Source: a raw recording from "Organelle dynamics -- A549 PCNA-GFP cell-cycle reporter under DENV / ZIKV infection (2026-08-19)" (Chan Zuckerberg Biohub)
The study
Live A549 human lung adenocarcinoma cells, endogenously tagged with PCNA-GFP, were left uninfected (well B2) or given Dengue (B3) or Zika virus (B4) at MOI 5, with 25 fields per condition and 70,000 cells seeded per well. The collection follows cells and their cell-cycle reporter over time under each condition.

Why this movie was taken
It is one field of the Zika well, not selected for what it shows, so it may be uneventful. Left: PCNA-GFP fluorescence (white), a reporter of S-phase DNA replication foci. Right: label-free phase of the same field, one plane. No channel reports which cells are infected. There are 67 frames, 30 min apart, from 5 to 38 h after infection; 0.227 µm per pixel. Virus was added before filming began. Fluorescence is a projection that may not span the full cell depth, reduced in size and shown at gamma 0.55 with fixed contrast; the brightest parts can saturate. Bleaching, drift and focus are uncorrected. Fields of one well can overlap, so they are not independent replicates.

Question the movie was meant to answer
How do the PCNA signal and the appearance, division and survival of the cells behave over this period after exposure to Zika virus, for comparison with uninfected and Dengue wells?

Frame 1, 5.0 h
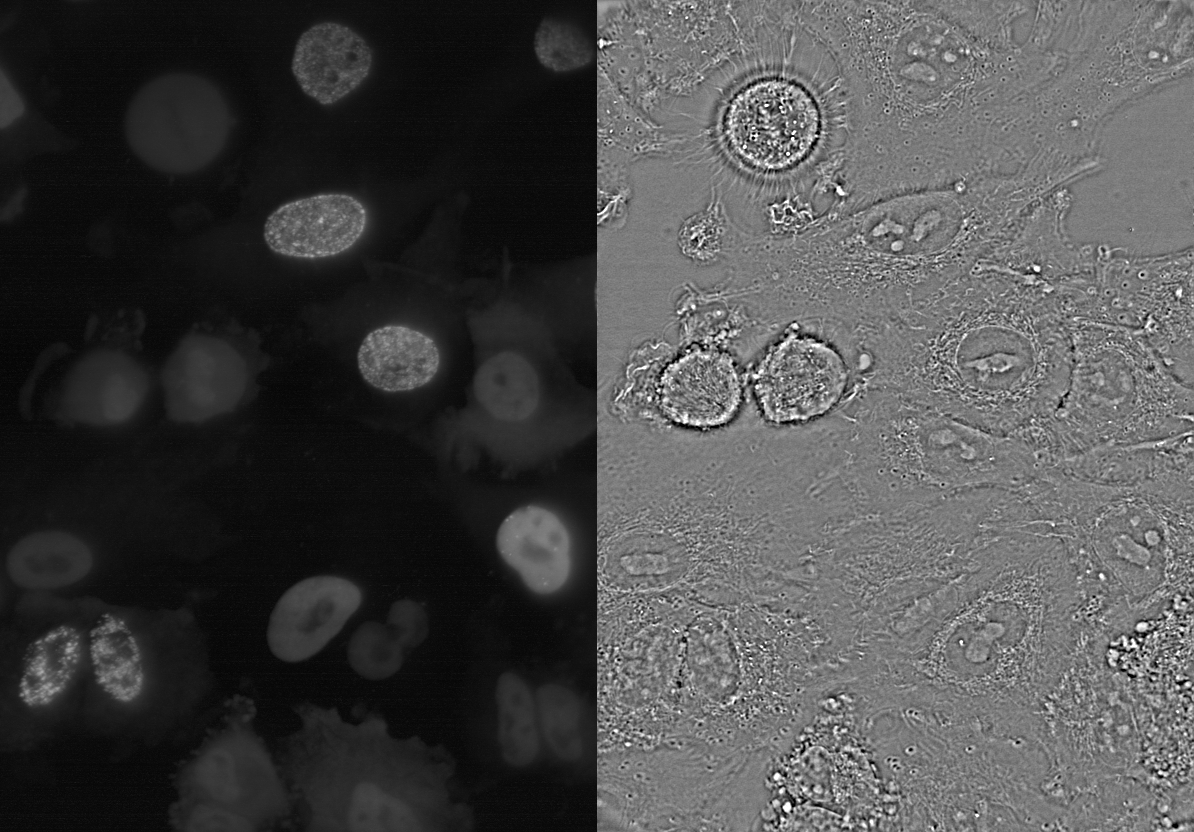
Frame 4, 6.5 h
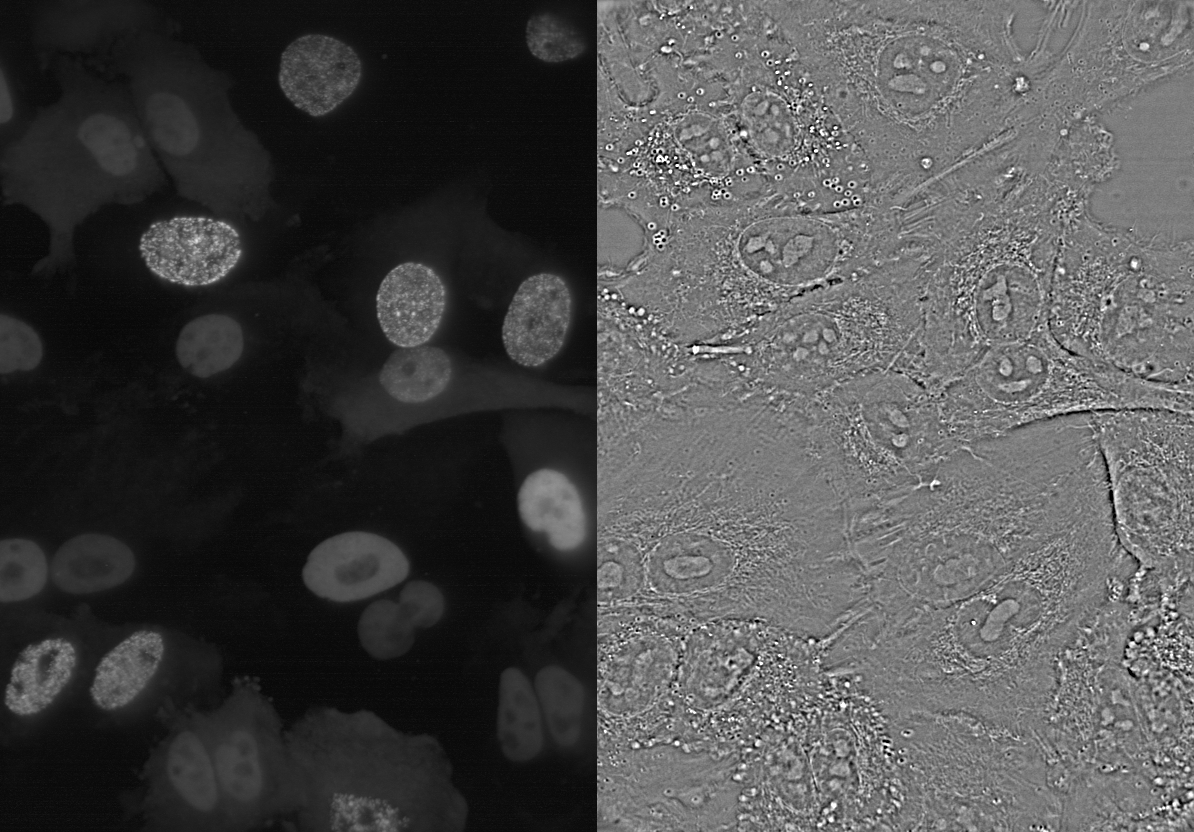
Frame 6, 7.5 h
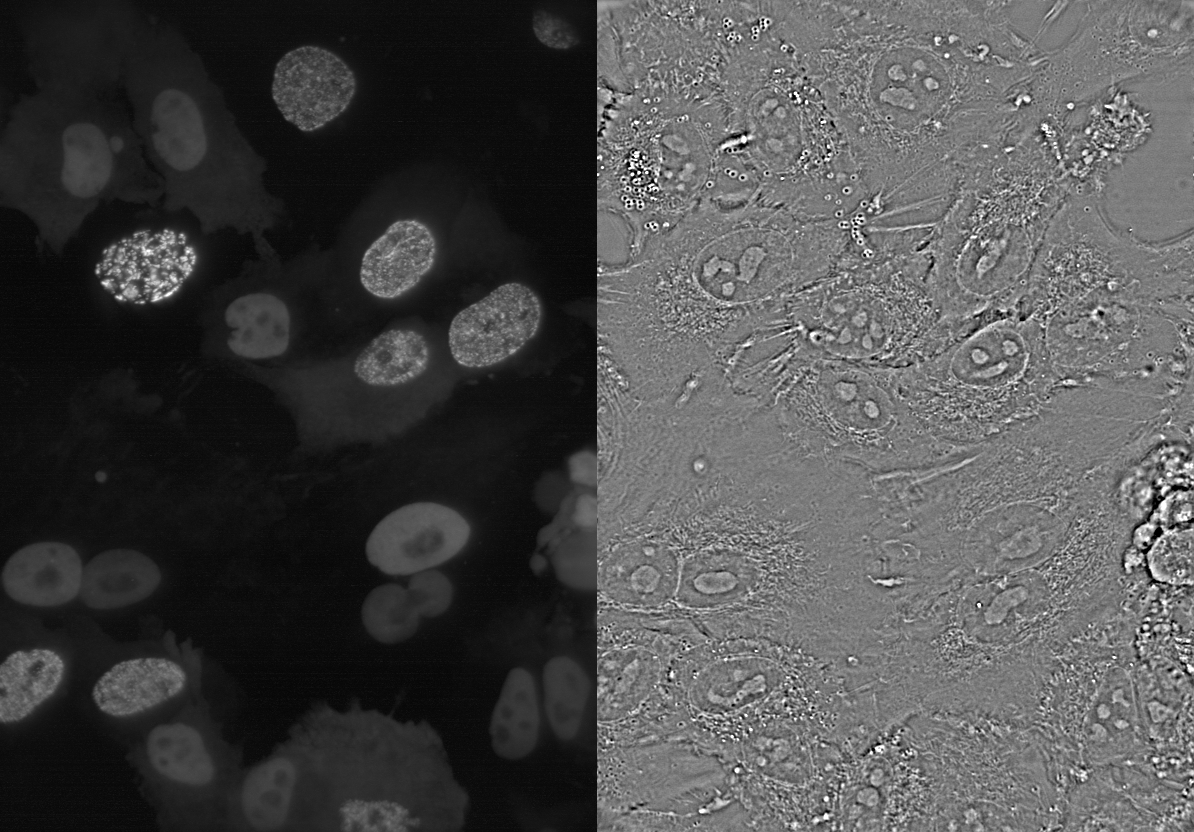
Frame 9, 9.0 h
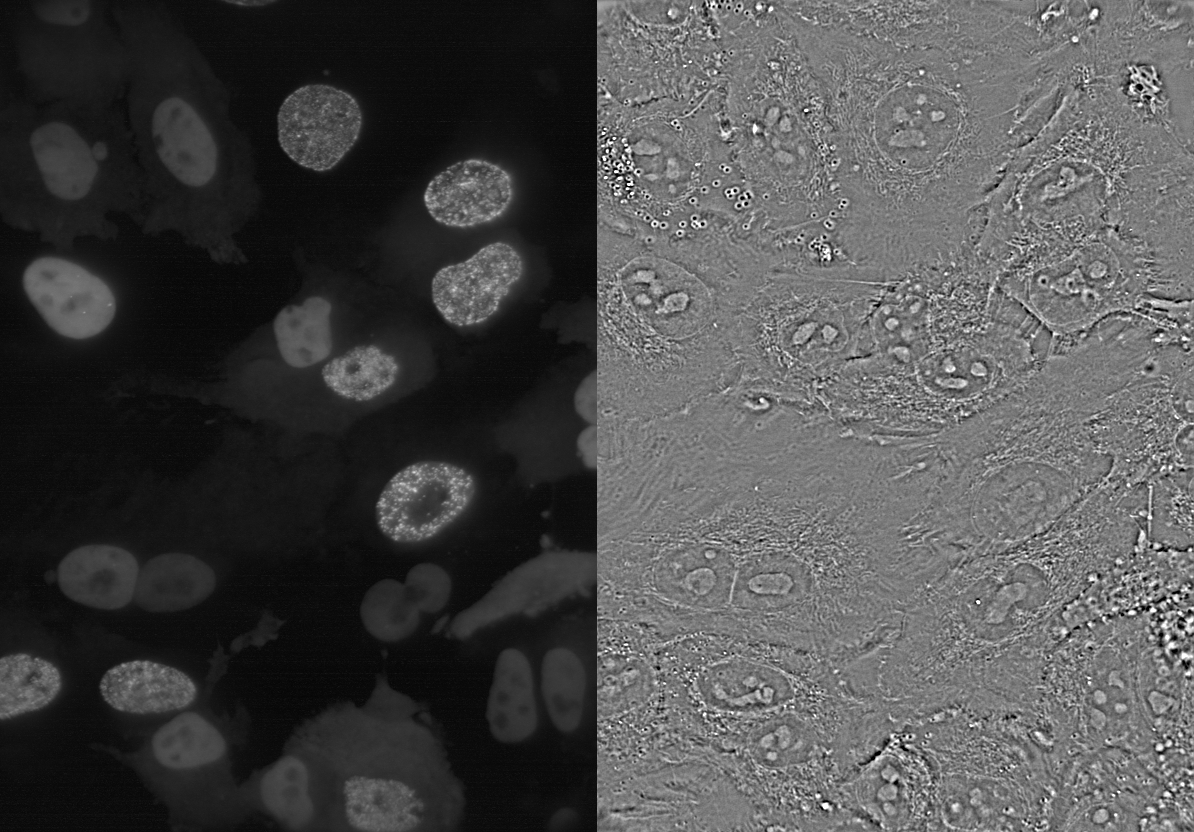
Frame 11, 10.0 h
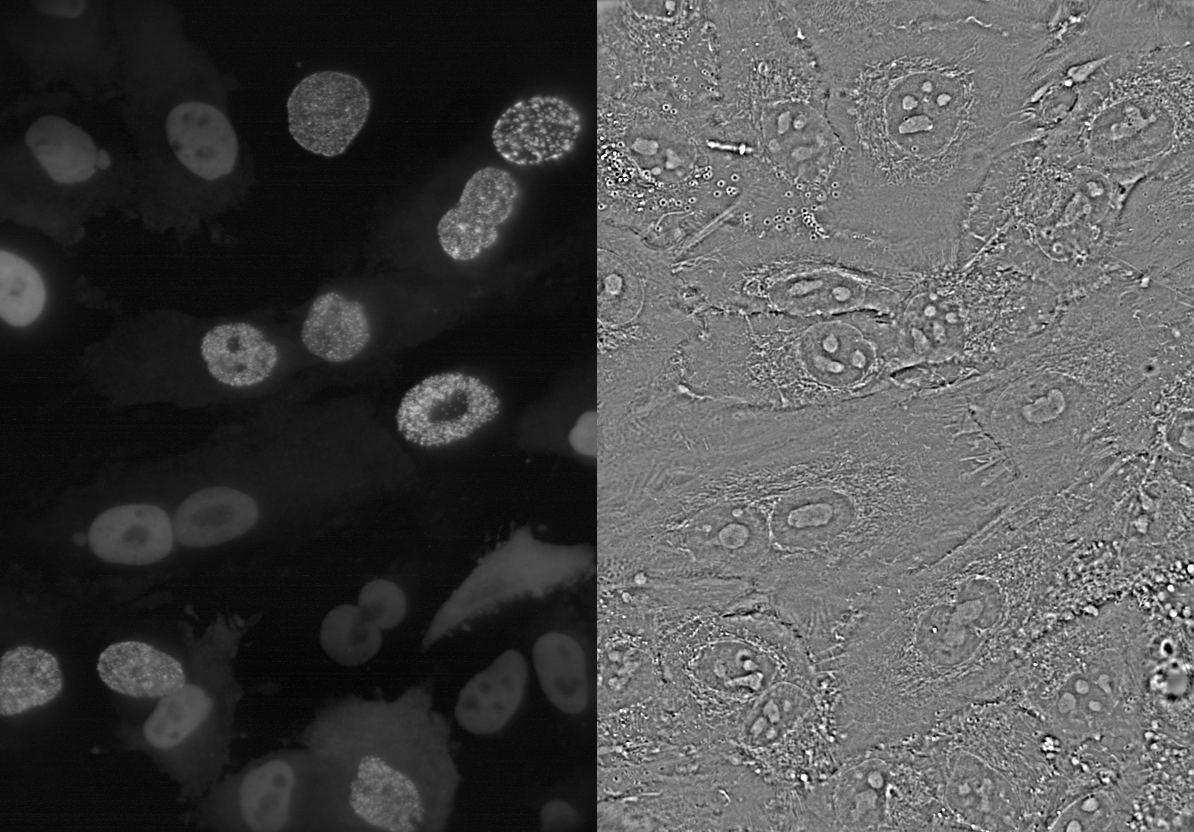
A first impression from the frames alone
Cytoplasmic PCNA in the lower-edge daughters was already present in the replicating mother. Seen: from 5 h to 21.5 h a broad fan of cytoplasm at the lower edge carries far more PCNA than most neighbours' cytoplasm. The focal nucleus in it runs from first foci at about 6 h to late clusters at 19 h. The envelope opens at 22.5 h and both daughters keep cytoplasmic PCNA to the end. The notes treated the retention as slow recovery after mitosis. Inference: since the mother replicated normally for about 13.5 h with this distribution, it may be a heritable cell property (import or export balance, tagged PCNA level, altered tag product) and not a mitotic or viral defect. Cytoplasmic PCNA is established in neutrophils, so regulated export is possible in principle. The fan could instead belong to an overlapping neighbour.

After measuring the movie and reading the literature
Cytoplasmic PCNA in a replicating cell precedes its division
One cell in the Zika well kept an unusually large share of its DNA-replication protein PCNA outside the nucleus while copying its DNA and in its two daughters, and one uninfected cell did likewise, so Zika is not required; whether daughters inherit the trait was tested weakly and not shown.

The tests for inheritance come first, because they fail or are missing. Comparing mothers with daughters in six sets gave rho 0.46, p=0.35. Drug, import-reporter, membrane-marker and infection tests cannot be run on these movies.

What is seen is solid but small in number. PCNA, the clamp that holds DNA polymerase on DNA, is mostly nuclear in interphase. Of 7 mother cells measured, 2 kept much of it in the cytoplasm while replicating: this cell and one multinucleate uninfected cell. Here, replication foci run from 6 h to 19 h, and the fan of cytoplasm holds 0.38 of the nuclear level at 5.5 h, falling to 0.17-0.19 before mitosis because the nucleus fills faster. Its perinuclear ring is 36-52, against medians of 5-7 and 95th percentiles of 21-23 around uninfected nuclei of similar brightness, though uninfected maxima reach 35-48. The fan belongs to this cell: it draws in when the envelope opens and divides with it.

Zika is not required, since an uninfected cell does the same through S phase and division. A viral contribution here is not excluded, because infection is not marked and the Dengue field has a higher upper tail.

A cytoplasmic mother is not required for cytoplasmic daughters either. Uninfected mothers at 0.04-0.07 gave 6 measured daughters at 0.38-0.82 at about 1.5-2 h; near 9-10 h 4 of 6 were still at 0.24-0.37 and 2 were about 0.1. This mother's two daughters were higher, 0.54-0.59 at 9.5 h, which fits inheritance but is one lineage. By 14 h the measurable daughter, 0.40, lies within the uninfected spread (0.57 in one daughter).

Could processing have made it? A projection of unknown depth mixes cell thickness into each ratio, gamma was inverted only approximately from 8-bit frames, bright nuclei can saturate, and horizontal bands cross frames 30 and 32. These can shift ratios but do not explain a sharp-edged cell-shaped fan seen for 17 h and drawn into one dividing cell. Excerpting matters more: the mother's nucleus is often cut by the frame, its birth was not filmed, and one daughter leaves.

Nearest opened paper: leukaemia cells with CRM1-dependent cytoplasmic PCNA and unchanged proliferation. Left as new is only the live view of two cells. Cause is untested. The useful outcome is a correction: the signal precedes mitosis, so the daughters' retention is not by itself evidence of a mitotic or viral defect. Lineages from all uninfected fields, matched for time since birth and total PCNA, would decide inheritance.

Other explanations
Overlapping neighbour owns the fan: under 0.03; it retracts and divides with this nucleus.

Mitotic defect alone: 0.05 as origin, since the signal precedes mitosis; ordinary slow clearing contributes to the daughters.

Zika-induced pore damage: 0.15 as main cause. For: Zika lowers nucleoporins in Huh-7 at 24 hpi; the Dengue movie has a higher upper ring tail than uninfected (95th 50, maximum 78 against 22.5 and 47.7 at N 200-350; one crowded field, not a test). Against: present at 5 h, ratio falls, an uninfected cell shows it, and the two Zika movies pooled have a tail (95th 27) close to uninfected. Infection of this cell is unknown, and the falling ratio is not decisive because the fan itself brightens.

Unfinished clearing from the mother's own birth, which was not filmed: 0.25 as contributor. For: ratio falls from 0.38 at 5.5 h. Against: cytoplasmic signal roughly doubles instead of declining.

More tagged PCNA alone: 0.15. Against: uninfected mothers with N 210-261 have cytoplasm 9-16, the fan at similar N 46-57. Total content and thickness unmeasured.

Altered or cleaved tag product, or clonal tag variation: 0.15, untestable; cells without visible PCNA signal show the line is heterogeneous.

Projection or display: see full report; under 0.05 for presence of the fan.

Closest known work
Nearest, PMC5069676 (opened in passages): HL-60R leukaemia cells have more cytoplasmic PCNA through CRM1-dependent export, with no difference in proliferation from the sensitive line. Same: cytoplasmic PCNA in dividing cells. Different: populations, fixed staining, drug resistance. What is left as new here is only a live single-cell account of 2 cells through S phase and division.

PMC5464964 (opened in passages): endogenous mRuby-PCNA reporter; PCNA disperses to cytoplasm at envelope breakdown; sister heterogeneity for cyclin D1. The passages read do not report hours-long cytoplasmic PCNA; the rest and the movies were not checked.

PMC9937922 (opened in passages): cytosolic PCNA roles in cancer cells; no lineages in the passages read.

PMC7354628 (opened in passages): nucleoporin loss in Zika and Dengue infection of Huh-7; not about PCNA in the passages read.

PMC3501000, PMC7377826 (not opened; abstract openings): cytosolic PCNA in neutrophils and osteoclasts. PMC3966871 (not opened): Dengue A549 proteome; PCNA not checked.

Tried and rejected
Automatic fan mask: shrank to a thin peripheral strip after frame 14 and gave a lower fan (30-40, ratio 0.13-0.16 late) than hand samples (52-62, 0.17-0.19); I prefer the hand samples, checked at several sites. With either, the fan is above the uninfected 95th percentile.

Measurements against the reading: correlation p=0.35. Uninfected daughters of a low-ratio mother reached 0.93 at +4 h and 0.57 at +14.5 h (A D1) and rose from 0.19 to 0.37 between +11.5 and +16 h (A D2), so daughter ratios do not fall steadily; single hand samples depend on cell thickness. Daughter E read 0.82 at +3 h. Uninfected ring maxima (35.5, 47.7) reach the main cell's values, in part probably from the uninfected high-ratio cell itself. Dengue rings reach 78, above the main cell. The uninfected high-ratio cell is multinucleate, so it is an imperfect match, and its daughters are seen for only about 2.5 h.

Second Zika and Dengue lineages were too crowded to follow safely.

